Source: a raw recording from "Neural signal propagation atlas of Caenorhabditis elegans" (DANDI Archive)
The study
The authors stimulate single head neurons of immobilized, awake C. elegans with a cell-sized two-photon spot, usually about every 30 s, while imaging calcium across the head, to measure how activity passes between neurons and compare this with the anatomical wiring.

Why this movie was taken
It is a short excerpt of one of many recordings collected for the atlas, not chosen for its content, so it may be uneventful. Young adult, wild-type background (AML462), with nuclear GCaMP6s and the light-activated actuator GUR-3/PRDX-2 throughout the neurons. Left: fluorescence; small spots are neuronal nuclei, brighter with more calcium. Right: change relative to the first 7 s, orange up, blue down, saturating at ±60%, each frame averaged with the one before. A ring marks the laser's aim from 3 s before each pulse, red during it: URYVR at 7.7-8.2 s, IL1DL at 38.5-39.0 s. A flash only during a pulse may be laser artefact. The clip lasts 59 s at 2 volumes/s; each frame is a maximum projection of about 25 planes, so depth is lost. No motion or bleaching correction; movement gives paired orange and blue edges. Scale not recorded; the view may be rotated or mirrored.

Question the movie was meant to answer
Does calcium change in the targeted neuron or in other neurons after each pulse, and if so where, when and in which direction?

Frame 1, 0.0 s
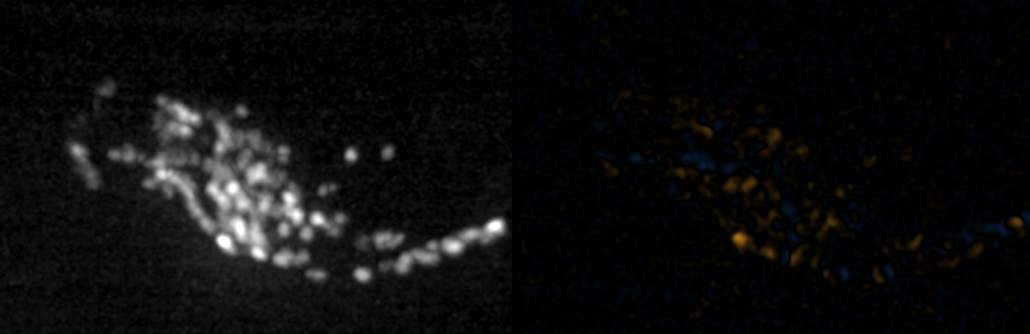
The worm's head houses most of its roughly 300 neurons, packed in ganglia around the pharynx and the nerve ring, where their processes exchange signals through chemical synapses, gap junctions and released neuropeptides. The crowded nuclei here are those ganglia. The sparse nuclei at one end are probably toward the nose, and the chain leaving the other end is probably the retrovesicular ganglion and ventral cord, which would put the ventral side along that edge. Nuclear GCaMP6s follows calcium entering the nucleus from the cell body, so it reports activity slowly and smoothed, and resting brightness also depends on expression.

GUR-3 with PRDX-2 makes the neurons light-sensitive, so the laser should depolarize a chosen cell. The test is whether URYVR, a putative head sensory neuron, and then IL1DL, an inner labial neuron, raise their own calcium and excite or inhibit others.

No pulse has come yet, so this is spontaneous activity in an awake, immobilized animal. One nucleus at the ventral edge of the ganglia stands clearly above its own 7 s mean, with weaker excess in a neighbour and scattered other cells, while an anterior patch sits slightly below. That ventral cell probably starts with higher calcium that soon falls, though bleaching or small movements could contribute.

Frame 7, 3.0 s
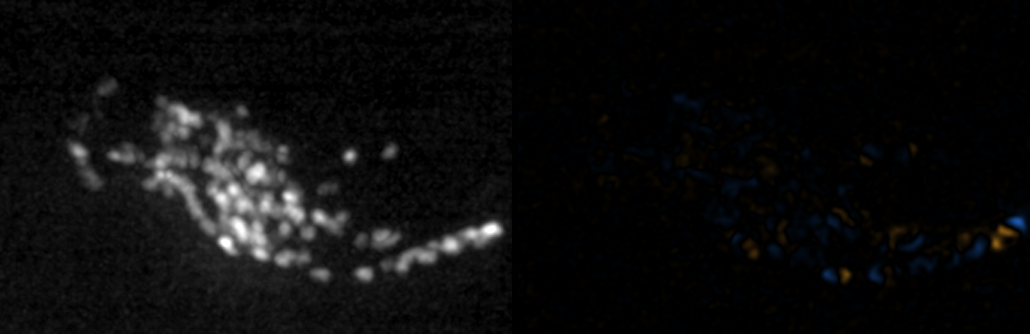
The neurons stay near baseline, and most of the change is the animal moving slightly. No pulse has been delivered, so nothing here is evoked. The excess in the ventral nucleus and scattered other cells has largely gone by about 1 s. Such a quick, shared loss is hard to explain by calcium decay, because nuclear GCaMP6s usually fades over seconds, so my earlier reading of a falling calcium signal in that ventral cell now looks weak; a small shift of tissue or focus, perhaps with early bleaching, is likelier.

From about 2 s, nuclei between the main ganglia and the probable ventral cord shift slightly away from the nose, giving paired gain and loss at their edges. By 3.0 s the far end of the cord has moved slightly toward the head. The tissue between is therefore slightly compressed or bent, probably because body-wall muscles still contract in this awake, immobilized worm. Those edge signals should not be read as neuronal excitation or inhibition.

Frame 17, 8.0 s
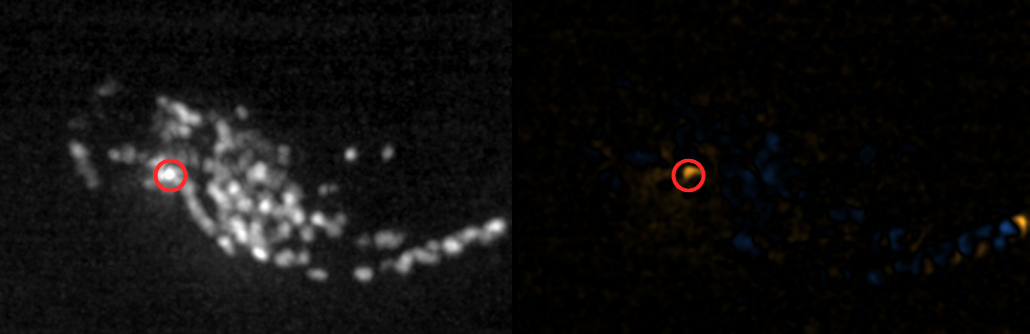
URYVR is now being stimulated: the laser should act through GUR-3 and PRDX-2 to depolarize it and let calcium in. Its nucleus stayed near baseline before the pulse and is clearly brighter at 8.0 s. Because a faint glow also spreads well beyond the cell during the pulse, laser light probably contributes, so only a rise that outlasts the pulse will show a calcium response.

No other neuron shows a convincing evoked change yet. A ventral-ganglion nucleus has been below its mean since about 5.5 s, with no matching gain beside it. This could be a spontaneous fall in calcium or a slight move in tissue position, but it began before the pulse, so URYVR did not cause it. Weak dimming in the middle ganglia also has precursors before the pulse.

The ventral cord's shift toward the head reverses by 5.5 s, when the edge pattern at its far end flips, as expected if body-wall muscle contracts and relaxes.

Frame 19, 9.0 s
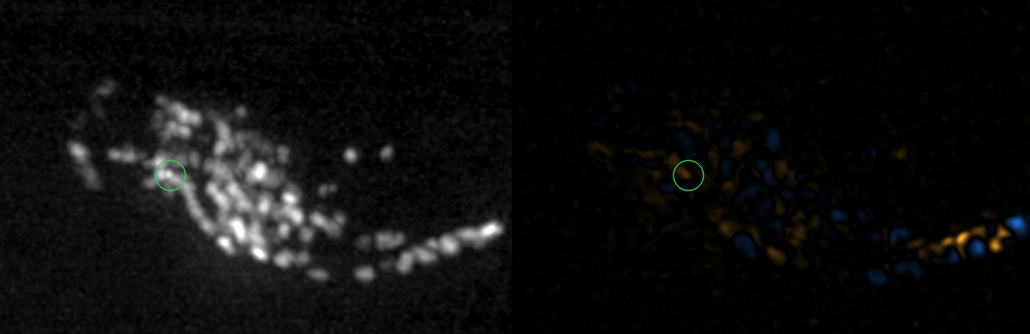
URYVR loses most of its flash as soon as the pulse ends at 8.2 s, so laser light made the peak, but part of the brightening stays. The surrounding glow fades, yet the nucleus itself holds about 30% above its level of 4-7.5 s through 8.5 and 9.0 s, more than averaging with the pulse frame can explain. A calcium rise in the depolarized cell would persist like this, because nuclear GCaMP6s fades over seconds. The excess is modest, and one earlier volume was nearly as bright, so it is a probable response rather than a certain one.

The nucleus just noseward of URYVR is also slightly brighter. It could be responding too, but its signal fluctuates almost as much without stimulation.

The ventral cord moves toward the head again, with loss at its far end and gains headward, while paired edges spread through the ganglia. Body-wall muscle is probably contracting; similar movement occurred before the pulse, so URYVR need not be the cause. The ventral-ganglion nucleus stays low, with gains now flanking it.

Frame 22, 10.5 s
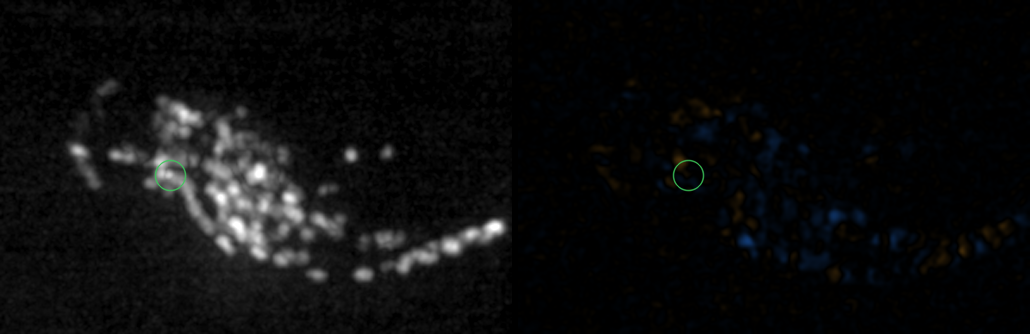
URYVR settles closer to its baseline but probably keeps a small calcium excess: its nucleus drops between 9.5 and 10.0 s and then lies roughly 10-15% above its earlier level at 10.5 s, about 2 s after the pulse. That is barely more than its own fluctuation, so any calcium the laser admitted through GUR-3 and PRDX-2 was modest.

The ventral cord slides back toward its starting position, as its paired gains and losses fade steadily, consistent with body-wall muscle relaxing.

Many nuclei in the middle and ventral ganglia now sit slightly below their means. This could be a shared fall in calcium, but the strongest patches move from the middle ganglia at 10.0 s toward the posterior ventral ganglia at 10.5 s, quicker than nuclear GCaMP6s usually fades. Tissue shift, perhaps with some bleaching, is more likely than inhibition driven by URYVR. The ventral-ganglion nucleus behaves differently: it keeps dimming, volume after volume, and has lost about a quarter to a third of its signal. A progressive loss in one cell suggests that its calcium is falling.

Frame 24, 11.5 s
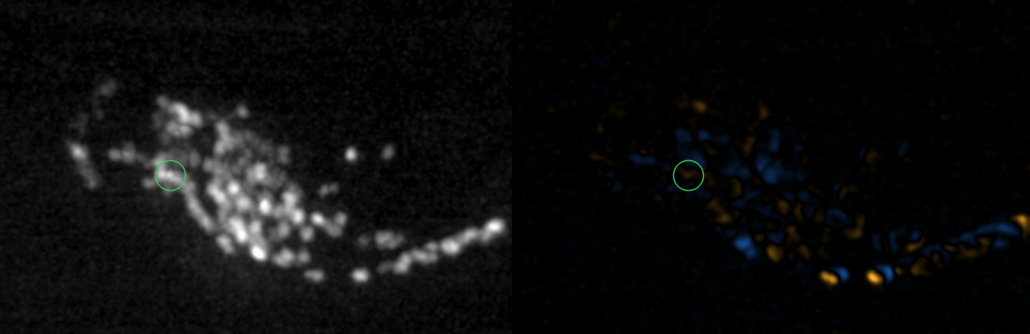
The worm moves again, and the tissue shift accounts for the strongest paired changes, while one neuron goes on dimming beneath it. Between 10.5 and 11.0 s, two isolated nuclei between the ganglia and the probable ventral cord step toward the head and are still displaced at 11.5 s, each gaining on its headward edge and losing on the other. The cord also shifts, so its relaxation was only temporary. Body-wall muscle probably contracted; URYVR need not have triggered this, since similar movements preceded its pulse.

In the middle ganglia, a previously bright nucleus dims within about 0.5 s, too abruptly for calcium clearance reported by nuclear GCaMP6s, so it probably moved relative to the imaging planes. The posterior ventral losses also weaken, further arguing against URYVR-driven inhibition.

The ventral-ganglion nucleus keeps losing signal, now more than a third, while holding its place as the tissue around it moves, which favours falling calcium over displacement. A neighbour farther back brightens; movement remains likely there. URYVR shows only a small gain.

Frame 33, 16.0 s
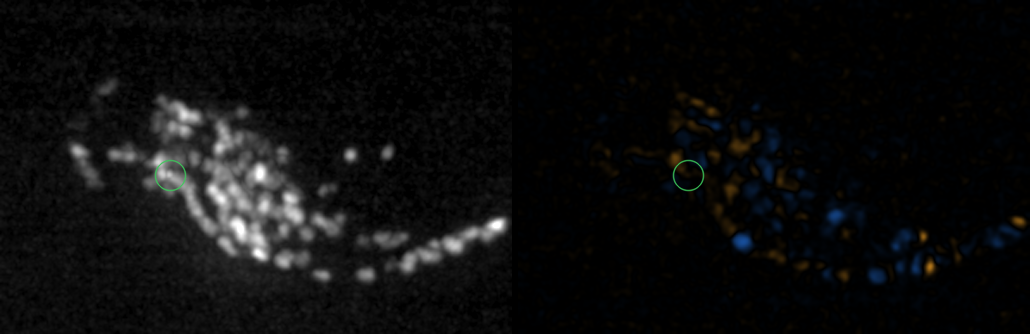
The ventral-ganglion nucleus now looks like a neuron whose calcium is steadily falling. Between 11.5 and 13.0 s the muscles apparently relax: the two isolated nuclei slide back and most edge pairs fade, yet this nucleus keeps dimming, to about half its early brightness by 16 s. Its fall began before the pulse, so URYVR did not cause it.

A second nucleus, at the posterior side of the ganglia, follows the same course without an equal gain beside it and has lost about a third of its signal. This pace suits falling calcium, perhaps because the cell is becoming less active, but slow drift in depth or bleaching could add to it. Its decline was already under way around the time of the pulse, which makes evoked inhibition doubtful.

Just noseward of URYVR, a neighbouring nucleus brightens from about 13 s and is roughly a quarter above its early level by 16 s. It could be a calcium rise, downstream of URYVR or spontaneous, starting about 5 s after the pulse. URYVR itself stays about 10% above its pre-pulse level. The isolated nucleus nearest the cord dims, but the cord shifts again by 16.0 s, so movement may explain that.

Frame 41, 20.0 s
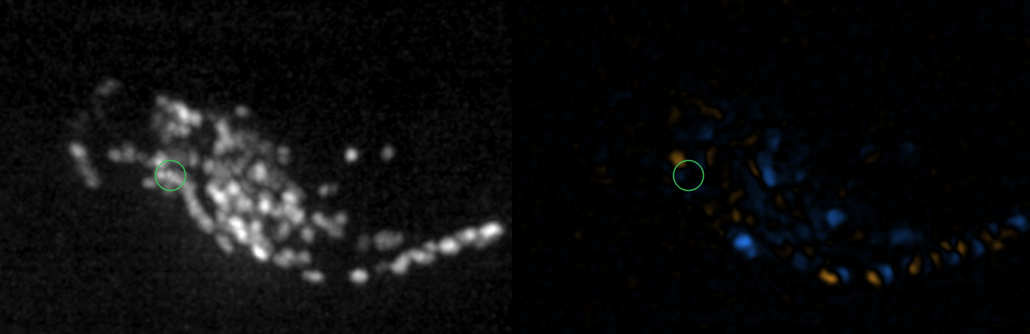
A neuron just noseward of URYVR goes through a probable calcium transient. Its whole nucleus brightens without moving, reaches about 45% above its early level at 17-19.5 s, and is already weaker at 20.0 s. Nuclear GCaMP6s rises and fades over such seconds, whereas displacement should give paired edges. It began roughly 5 s after the pulse, so it could be a slow response to URYVR, but one event cannot separate this from spontaneous activity. URYVR itself has slipped below its early level.

Two other neurons keep dimming while the body-wall muscles relax and contract around them. Tissue movement around 16.5 s largely subsides by 17.5 s, yet the ventral-ganglion nucleus has lost about half its signal and the posterior nucleus more than a third. That strengthens a real fall, perhaps from reduced activity, although bleaching or a depth shift could contribute. Weaker dimming across the middle ganglia looks more like these shared effects than widespread inhibition.

By 20.0 s the two isolated nuclei and the cord step toward the head again, with paired gains and losses, probably another muscle contraction.

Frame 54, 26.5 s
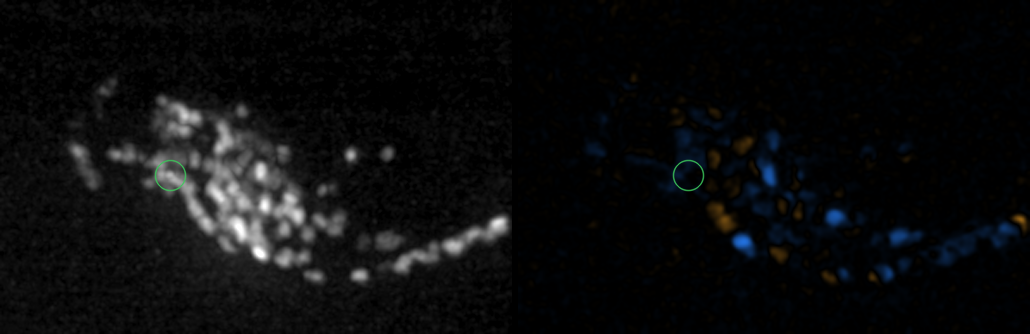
The neuron noseward of URYVR ends its transient: its nucleus falls back to its early level by about 23-24 s and then slightly below. A rise over several seconds followed by a decay of similar length is what nuclear GCaMP6s shows after a burst of activity, so calcium is a better reading than tissue movement, although its link to URYVR remains unproven. URYVR itself is below its early mean 18 s after its pulse.

The ventral-ganglion and posterior ganglion neurons keep sinking, to more than half and nearly half below their early signal, even as body-wall muscle relaxes and the cord's paired edges mostly fade by 22-23 s. A nucleus beside the start of the cord joins them, about 40% down. Bleaching alone should not single out three cells so strongly, but a lasting depth shift is possible. A middle-ganglion nucleus is dimmer too, with a thin gain beside it that leaves displacement possible.

Just noseward of the low ventral nucleus, one or two neighbours gain unevenly from about 21 s. The gain waxes and wanes as the tissue moves, so displacement and calcium could both contribute. Edge pairs returning by 26.5 s suggest another small contraction.

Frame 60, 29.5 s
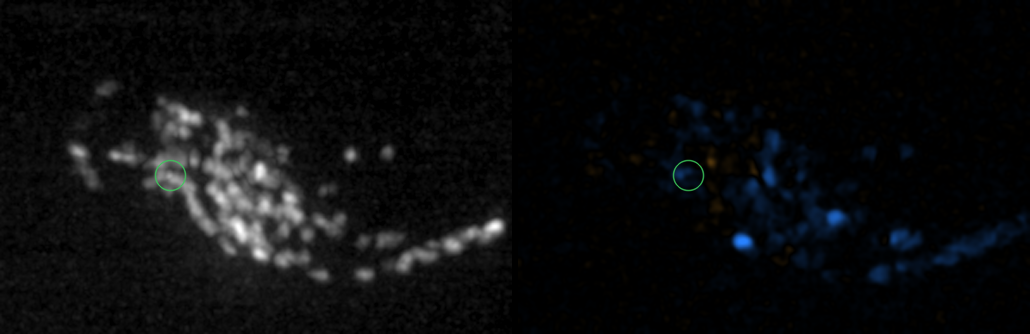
The quiet neurons in the ventral and posterior ganglia keep their lowered signal as the surrounding tissue settles, which strengthens a sustained, spontaneous fall in their calcium. The far end of the cord loses its gain between 27.0 and 27.5 s, and edge pairs elsewhere mostly fade by 29.5 s, probably as body-wall muscle relaxes. Neither low nucleus recovers with this movement, although a lasting depth shift remains possible.

The neighbours noseward of the low ventral nucleus weaken unevenly, then lose much of their remaining gain between 29.0 and 29.5 s, along with edges elsewhere. Displacement therefore makes up part of this gain, though the farther neighbour stays slightly bright and could hold a little extra calcium. The middle-ganglion nucleus stays only moderately low.

With movement reduced, weak loss remains across the ganglia, the cord and the isolated nuclei. Loss shared so broadly suggests bleaching more than network-wide inhibition. The neuron noseward of URYVR has sunk below its early level after its transient, and URYVR is also low 21 s after its pulse, with no late rise.

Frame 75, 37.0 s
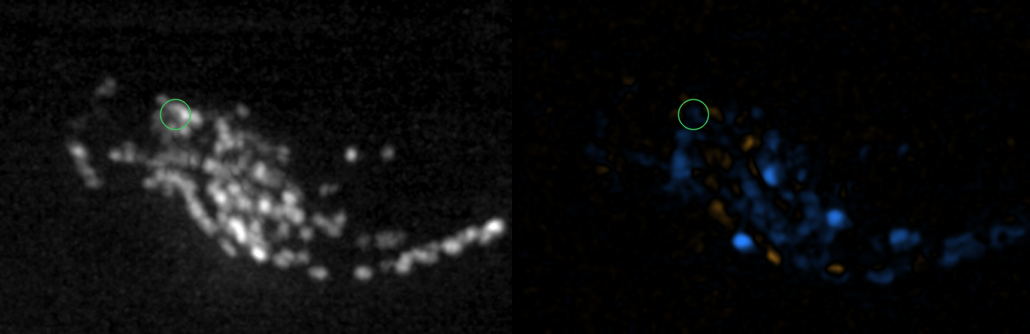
Before the second pulse, the network shows only activity not tied to a new stimulus. IL1DL, now the target, lies within a small cluster of nuclei; the bright nucleus at the tailward edge of the aimed spot is probably the target and sits about 10% below its early level, steady for several seconds, with weak gains at the cluster's borders. A later rise there must be judged against this background.

The ventral and posterior ganglion neurons remain low through renewed movement, and the nucleus beside the start of the cord has now lost nearly half its signal, still consistent with sustained falls in calcium. The middle-ganglion nucleus is dim but fluctuates, and the thin gain beside it keeps displacement likely.

The neighbours noseward of the low ventral nucleus brighten again by 31 s and fluctuate, as other edge pairs return. Tissue movement, probably from small muscle contractions, explains the fluctuation; the cord's far end likewise gains only briefly at 32 s.

URYVR and the neuron just noseward of it have dimmed gradually and lie roughly a third below their early levels almost 29 s after the pulse. That slow course fits falling calcium with some bleaching, and it is too late to suggest an evoked response.

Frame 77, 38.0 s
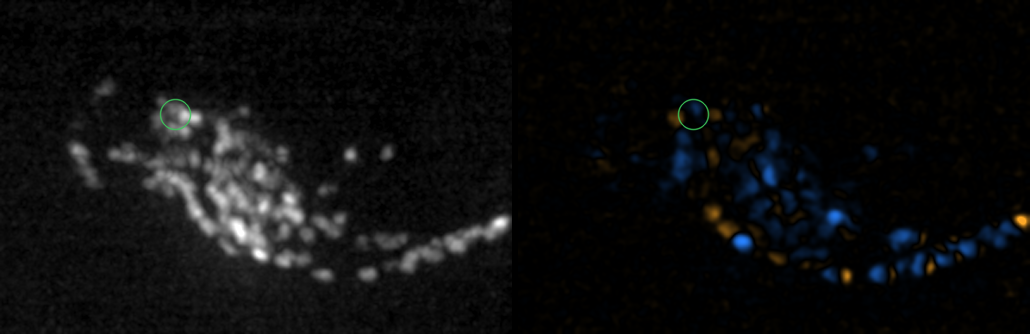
The ventral cord now slides away from the head, and body-wall muscle probably drives this rather than any change in motor neuron calcium. The shift begins near the ganglia by 37.5 s and reaches the far end by 38.0 s, where the last visible nucleus gains strongly. Most cord nuclei lose signal on their headward side and several gain on the other, the pattern expected when cells are displaced together. The two isolated nuclei between ganglia and cord move tailward with them, while nuclei inside the ganglia hardly move, so the tissue is stretching or bending where the cord leaves the head. Muscle behind the head may be pulling, or shortened tissue may be relaxing.

IL1DL remains unstimulated. It stays slightly below its early mean, while gains on both flanks, stronger on the noseward side by 37.5 s, predate the pulse and cannot be responses to it.

The ventral and posterior ganglion neurons stay low. The ventral one's noseward neighbours brighten again as the tissue moves, so displacement explains at least part of their gain.

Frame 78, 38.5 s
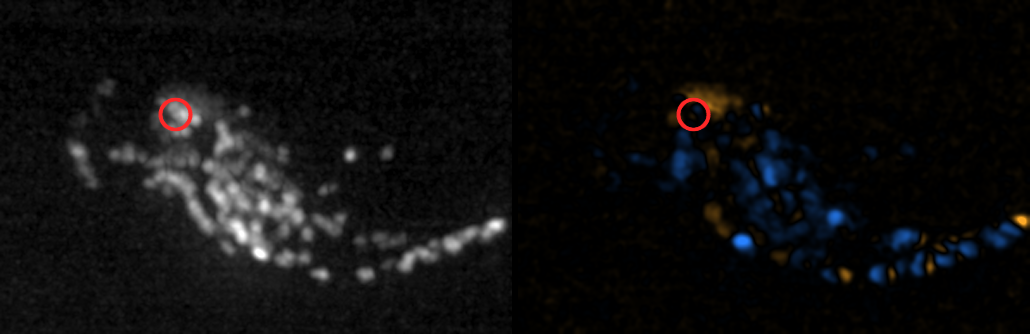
IL1DL is now receiving its pulse, which should open the GUR-3/PRDX-2 pathway and depolarize it, but no calcium rise shows yet: the bright nucleus at the tailward edge of the aimed spot is at its pre-pulse level. A diffuse gain appears beside it, along the outer edge of the head and a little tailward, and the dim space at the centre of the aim brightens too. This patch has no nuclear shape and appears within one volume of pulse onset, so it is probably laser-excited glow rather than neighbouring neurons being recruited. Slow calcium entry into the nucleus could hide an early response, so the next few seconds are the real test.

No other neuron changes convincingly. The ventral, posterior and middle-ganglion nuclei stay low, as before the pulse. The ventral neuron's noseward neighbours weaken slightly. The cord is already springing back from its tailward shift, with part of the edge pattern carried over by averaging, so the muscle-driven displacement lasted only about a second and is independent of IL1DL.

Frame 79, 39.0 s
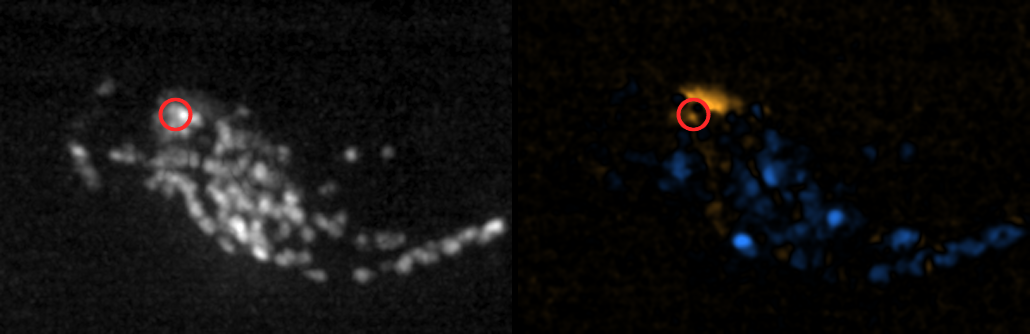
IL1DL probably begins to respond: the nucleus at the tailward edge of the aimed spot brightens by about a third over its pre-pulse level between 38.5 and 39.0 s. The pulse is still on and the diffuse glow along the outer edge of the head is strong, so part of this gain may be laser light. Light already filled the aimed spot at 38.5 s, however, when this nucleus had not brightened, which hints that calcium is now entering through the GUR-3/PRDX-2 pathway. If so, the nucleus should stay bright after the glow disappears. The aim is not exactly on this nucleus, so a close neighbour of IL1DL could be the cell responding.

The ventral cord moves back toward the head: its far nucleus loses its gain and mild loss replaces most edge pairs, probably as body-wall muscle relaxes or shifts its pull. The ventral neuron's noseward neighbours fade alongside this, favouring displacement there. The ventral, posterior and middle-ganglion nuclei stay low, and no other neuron shows a convincing response.

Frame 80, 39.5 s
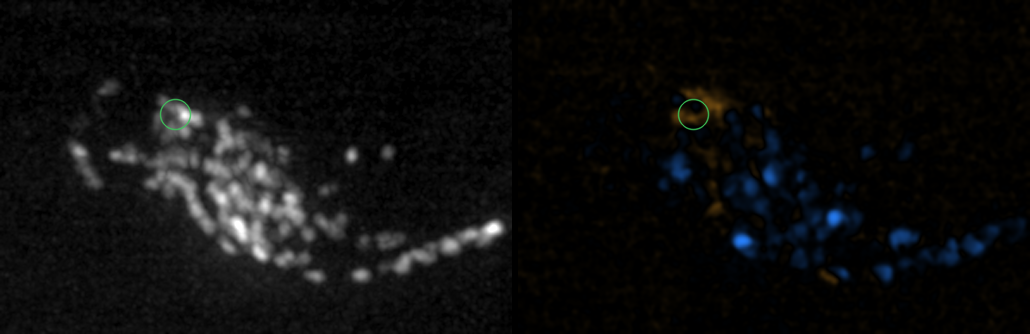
IL1DL, or a cell immediately beside it, stays active after the laser stops. The nucleus at the tailward edge of the aimed spot is still more than a quarter brighter than before the pulse at 39.5 s, although the glow has gone and survives in the change signal only because averaging carries over light from 39.0 s. The dim space at the centre of the aim has returned to baseline, so the laser's own light is over. The nucleus has not shifted appreciably and no matching loss lies beside it, so a calcium rise after depolarization is the likeliest reading. Because the cell began slightly below its early mean, the gain looks smaller when judged against the first seconds.

No other neuron brightens or dims in a way that suggests a signal from IL1DL. The ventral, posterior and middle-ganglion neurons stay low. A new gain-loss pair where the ganglia meet the cord suggests that muscle is still shifting the tissue.

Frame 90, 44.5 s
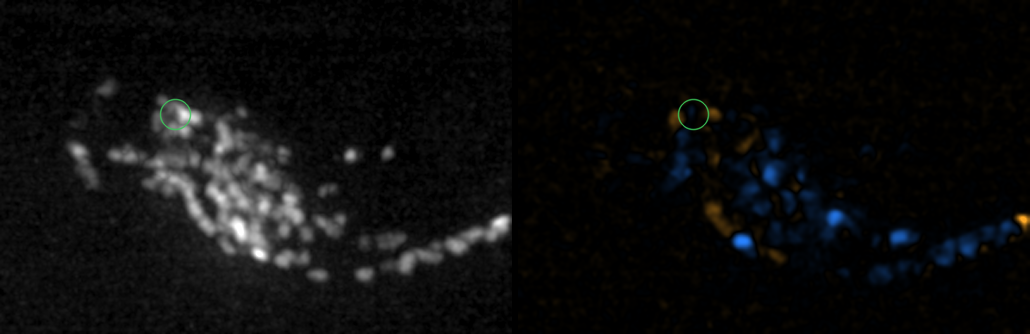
IL1DL, or the nucleus beside its aim, holds a calcium rise that clearly outlasts the pulse. The laser glow is gone, yet this nucleus stays about 25% above its pre-pulse level through 44.5 s, dipping near 41.5 s and recovering by 43 s. The neighbouring nuclei and the shape of the cell hardly change, so neither tissue shift nor focus explains it well, and nuclear GCaMP6s retains such a signal for seconds. A laser-induced change in the indicator is a less likely alternative. The rise is larger than any step this nucleus made before the pulse.

Just noseward of URYVR, the neuron that had fallen to about a third below its early level starts to recover at about 42 s. This could be a slow downstream response or spontaneous activity.

Small gains on IL1DL's flanks also strengthen, but both were present before the pulse. The cord's far end gains briefly at 42 and 44.5 s and the low ventral nucleus's noseward neighbours fluctuate, probably from small muscle contractions. The ventral, posterior and middle-ganglion nuclei stay low, so the pulse did not visibly alter their state.

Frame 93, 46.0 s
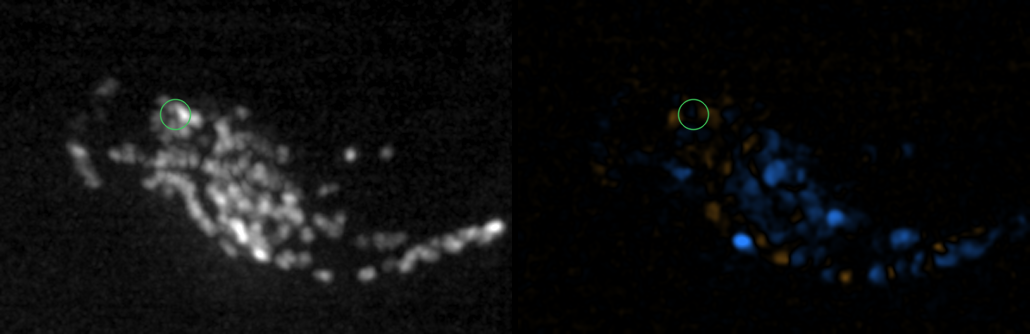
IL1DL's probable response continues about 7 s after its pulse: the nucleus at the tailward edge of the aim is still bright at 45.5-46 s, while the tissue around the cord moves. The gains on the cluster's flanks shrink, so they do not follow the target and are better explained by displacement. The neuron just noseward of URYVR keeps recovering, its earlier loss now small.

The ventral cord is being compressed lengthwise, probably by body-wall muscle shortening behind the head. Its far nucleus keeps a strong gain through 45.0 s, then loses it by 45.5 s as the cord's end slides headward. By 46.0 s, nuclei where the ganglia meet the cord have stepped the other way, toward the tail, with paired gains and losses, and farther along the cord thin gains line the edge opposite the losses. Motor neuron calcium would not produce such a directional pattern.

The ventral, posterior and middle-ganglion nuclei remain low. The nucleus beside the start of the cord, now at about half its early signal, also stays dim throughout this movement, so lower calcium or a lasting depth shift is likelier than lateral displacement.

